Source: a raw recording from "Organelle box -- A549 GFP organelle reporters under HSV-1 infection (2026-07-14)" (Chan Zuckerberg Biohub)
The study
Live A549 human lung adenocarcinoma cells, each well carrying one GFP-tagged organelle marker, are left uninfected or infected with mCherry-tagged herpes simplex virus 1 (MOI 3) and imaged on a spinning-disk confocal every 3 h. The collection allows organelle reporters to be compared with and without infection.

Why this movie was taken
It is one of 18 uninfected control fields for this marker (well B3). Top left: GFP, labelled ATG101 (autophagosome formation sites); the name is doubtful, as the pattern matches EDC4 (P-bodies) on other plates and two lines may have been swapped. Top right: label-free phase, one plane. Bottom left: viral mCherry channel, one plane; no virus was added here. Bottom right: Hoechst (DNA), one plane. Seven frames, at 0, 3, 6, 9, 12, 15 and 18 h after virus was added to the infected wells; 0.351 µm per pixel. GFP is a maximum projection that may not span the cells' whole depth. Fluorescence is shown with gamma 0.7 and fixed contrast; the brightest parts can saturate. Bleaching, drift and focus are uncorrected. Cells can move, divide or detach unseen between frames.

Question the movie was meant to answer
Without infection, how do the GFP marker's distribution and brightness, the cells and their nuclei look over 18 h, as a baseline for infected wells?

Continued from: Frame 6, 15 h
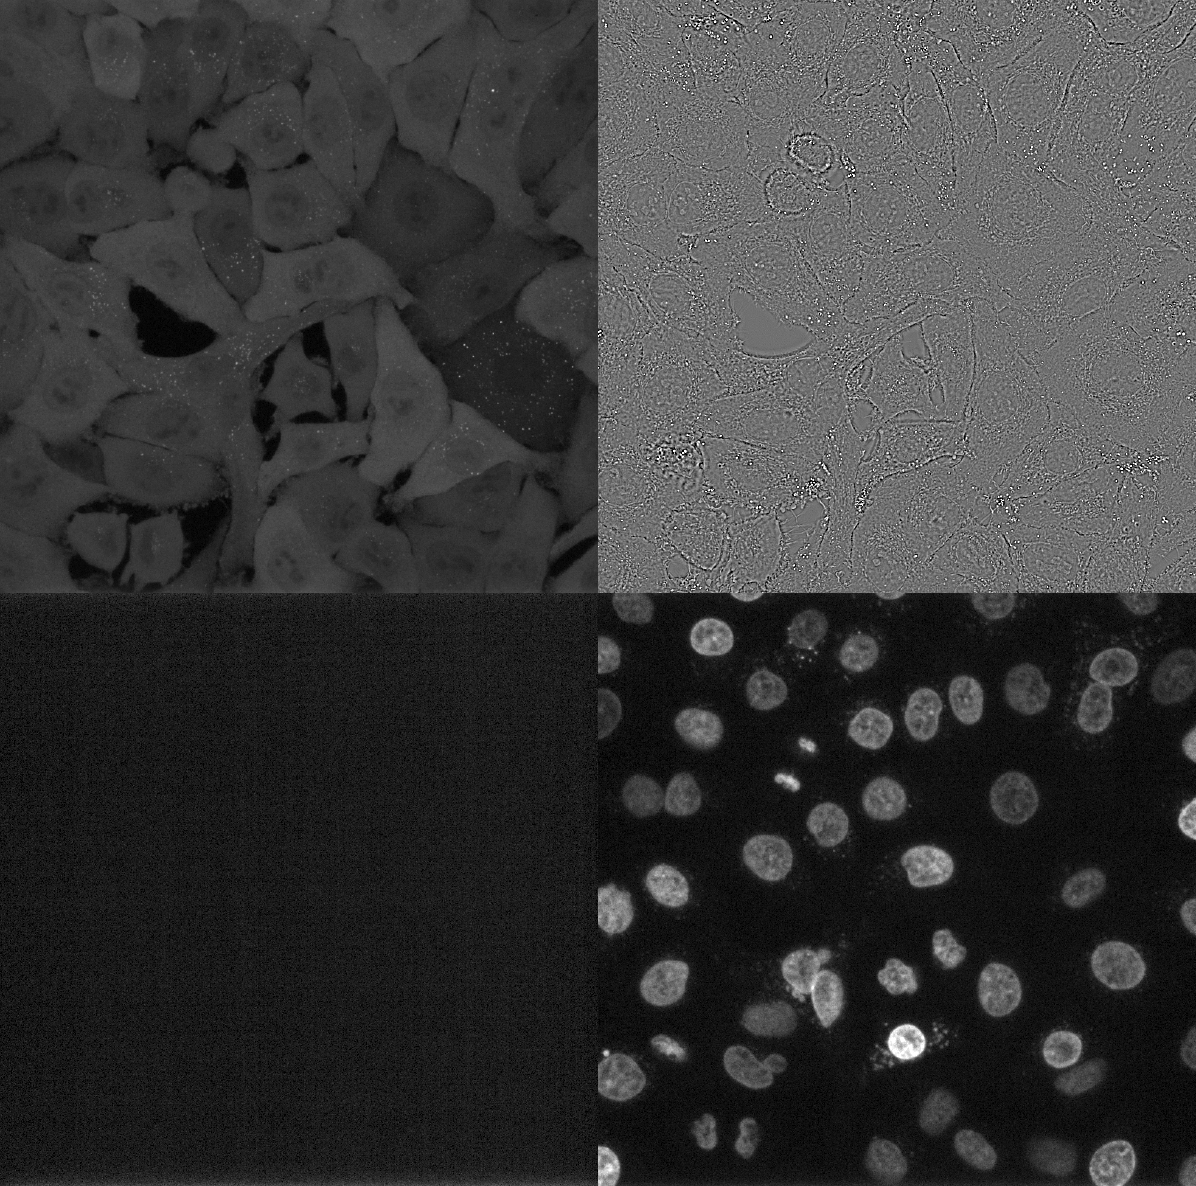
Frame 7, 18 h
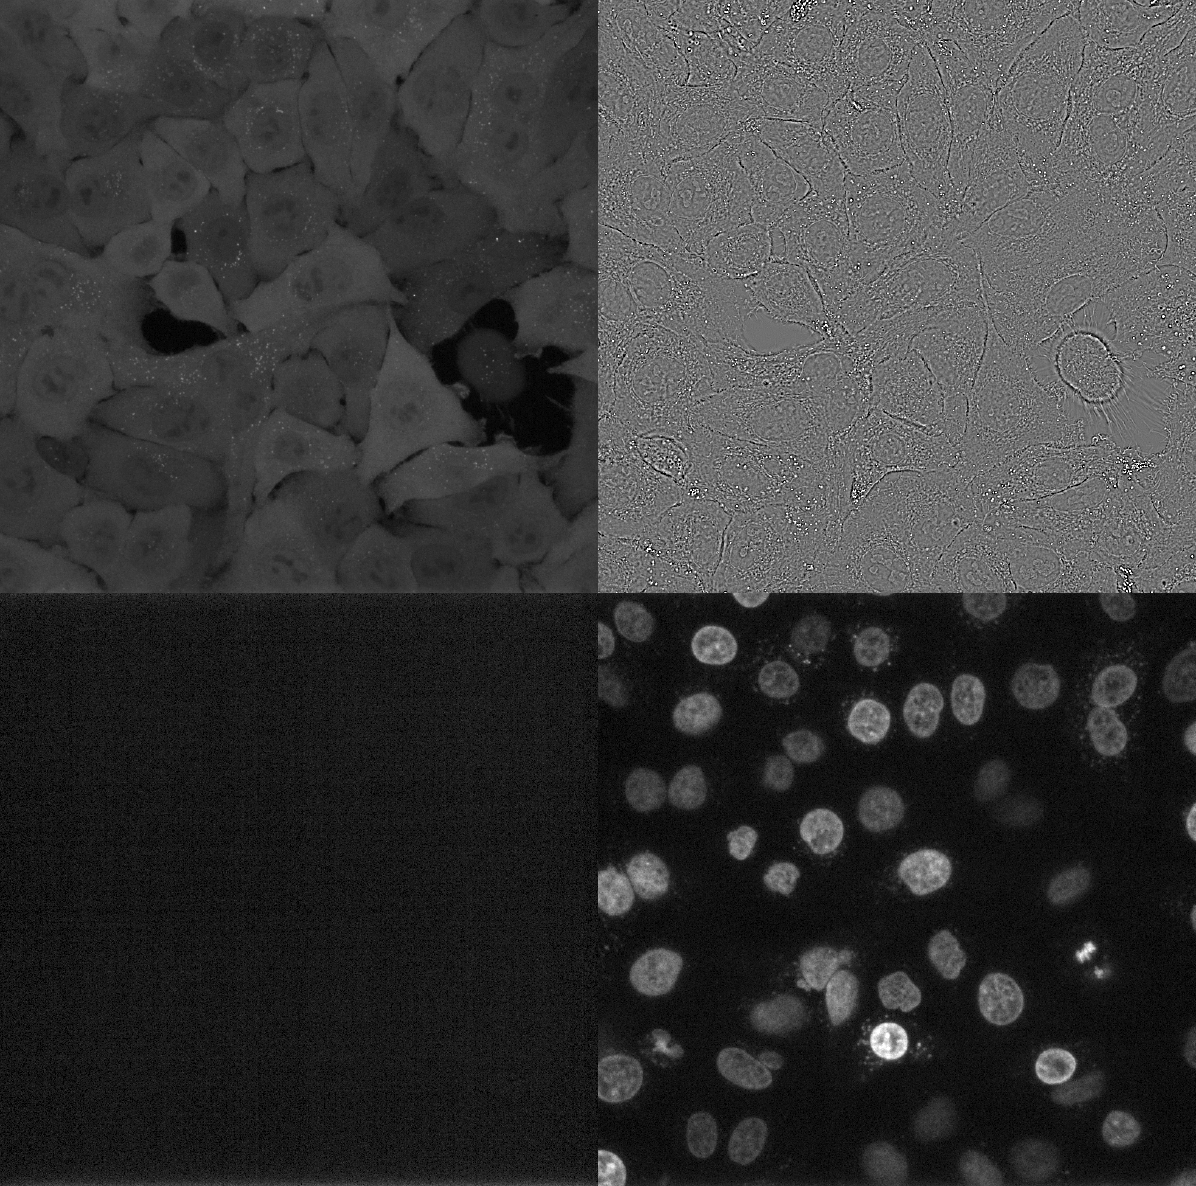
The monolayer is still dividing, and the dim, richly dotted cell has now entered mitosis. It has rounded up, baring substrate crossed by radiating retraction fibres, and its large nucleus has become condensed chromatin in two unequal masses. This could be anaphase cut obliquely or chromosomes not yet aligned. Its GFP puncta have thinned sharply, from roughly fifty bright dots at 15 h to under ten, but a small cluster still shows against the diffuse pool. So many dots fading within 3 h suggests partial mitotic disassembly, although rounding could hide or blur some. P-bodies disperse in mitosis (PMC3534667), but autophagosome formation is also repressed then (PMC7138195), so the drop does not identify the marker.

The telophase pair from 15 h now has smooth interphase nuclei in spread cells, and the other young pairs have larger, rounder nuclei. Two more large nuclei have been replaced by pairs, one small and lumpy beside the original gap, the other dim and out of focus.

Re-spreading daughters have filled the central gaps. The vacuolated cell has shrunk into a compact body with ragged DNA, reviving my reading of degeneration. Puncta persist in the three-armed cell, and mCherry remains empty.

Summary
These uninfected A549 cells form an adherent, cycling epithelial sheet. They fill open substrate by crawling and spreading, and divide by briefly rounding up and then re-spreading. At 0 h the sheet was broken by a wide gap, and at least two cells appeared to be in mitosis; by 3 h each had given two interphase nuclei. Open substrate fell from about 34% of the field at 0 h to 6% at 9 h and 3% at 18 h. New nuclear pairs appeared at 3, 9, 12, 15 and 18 h, most clearly at 15 h, when late mitotic and young daughter cells coexisted. The GFP-tagged protein kept a diffuse pool and compact puncta throughout. Between 0 and 3 h the diffuse signal fell by about 16% and bright puncta became three to four times sparser. The diffuse pool then partly recovered and held steady, so bleaching alone is unlikely; puncta stayed sparse. Puncta varied between cells and persisted in the three-armed cell for 18 h. They were reduced but not abolished in the dim cell as it entered mitosis. One vacuolated cell probably degenerated.

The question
The movie answers this partly. Without virus, cells stayed attached, spread and divided (3, 9, 12, 15 and 18 h), and most nuclei remained smooth ovals with ordinary chromatin texture. The marker stayed diffuse plus punctate in every frame, while mCherry stayed empty. Useful baseline cautions are that rounding, fewer puncta and condensed DNA occur in normal mitosis (15 and 18 h), and that GFP dims and loses bright puncta without infection between 0 and 3 h. The same early fall occurs in a second field of this well and in another uninfected well, so 0 h is a poor sole reference for infected wells. Absolute brightness and puncta counts are less secure because bleaching, focus and thickness are uncorrected. The movie cannot tell P-bodies from autophagosome sites: both are reported to decline in mitosis, and bright dots remaining in mitotic cells fit complete P-body dispersal poorly.

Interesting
1. The dimmest GFP cell on the right was among the richest in puncta, then kept under ten of roughly fifty bright dots on entering mitosis at 18 h. Assembly may depend on cell state more than on tagged-protein level. Two rounded cells with condensed chromatin at 0 h also held bright dots, so dispersal may be incomplete or late. The fall is moderately certain, as rounding can hide dots. Imaging full-depth stacks every few minutes, with DCP1A and ATG13 stained afterward, would test both timing and identity.

2. A small round nucleus below centre, already bright in Hoechst at 0 h, became brighter from 6 h and did not visibly divide, while specks outside it became prominent. Similar specks surround other nuclei. They could be dye in lysosomes, mitochondrial DNA, DNA fragments or mycoplasma; I am unsure which. LysoTracker, anti-DNA with TOM20, and mycoplasma PCR would separate them.

3. An elongated nucleus at lower left carried a small bud or micronucleus through 18 h without visible division. Its persistence is fairly clear, but its connection is not. If its envelope ruptures, it could activate cGAS and alter baseline antiviral signalling. Lamin B1 and cGAS staining would test this.

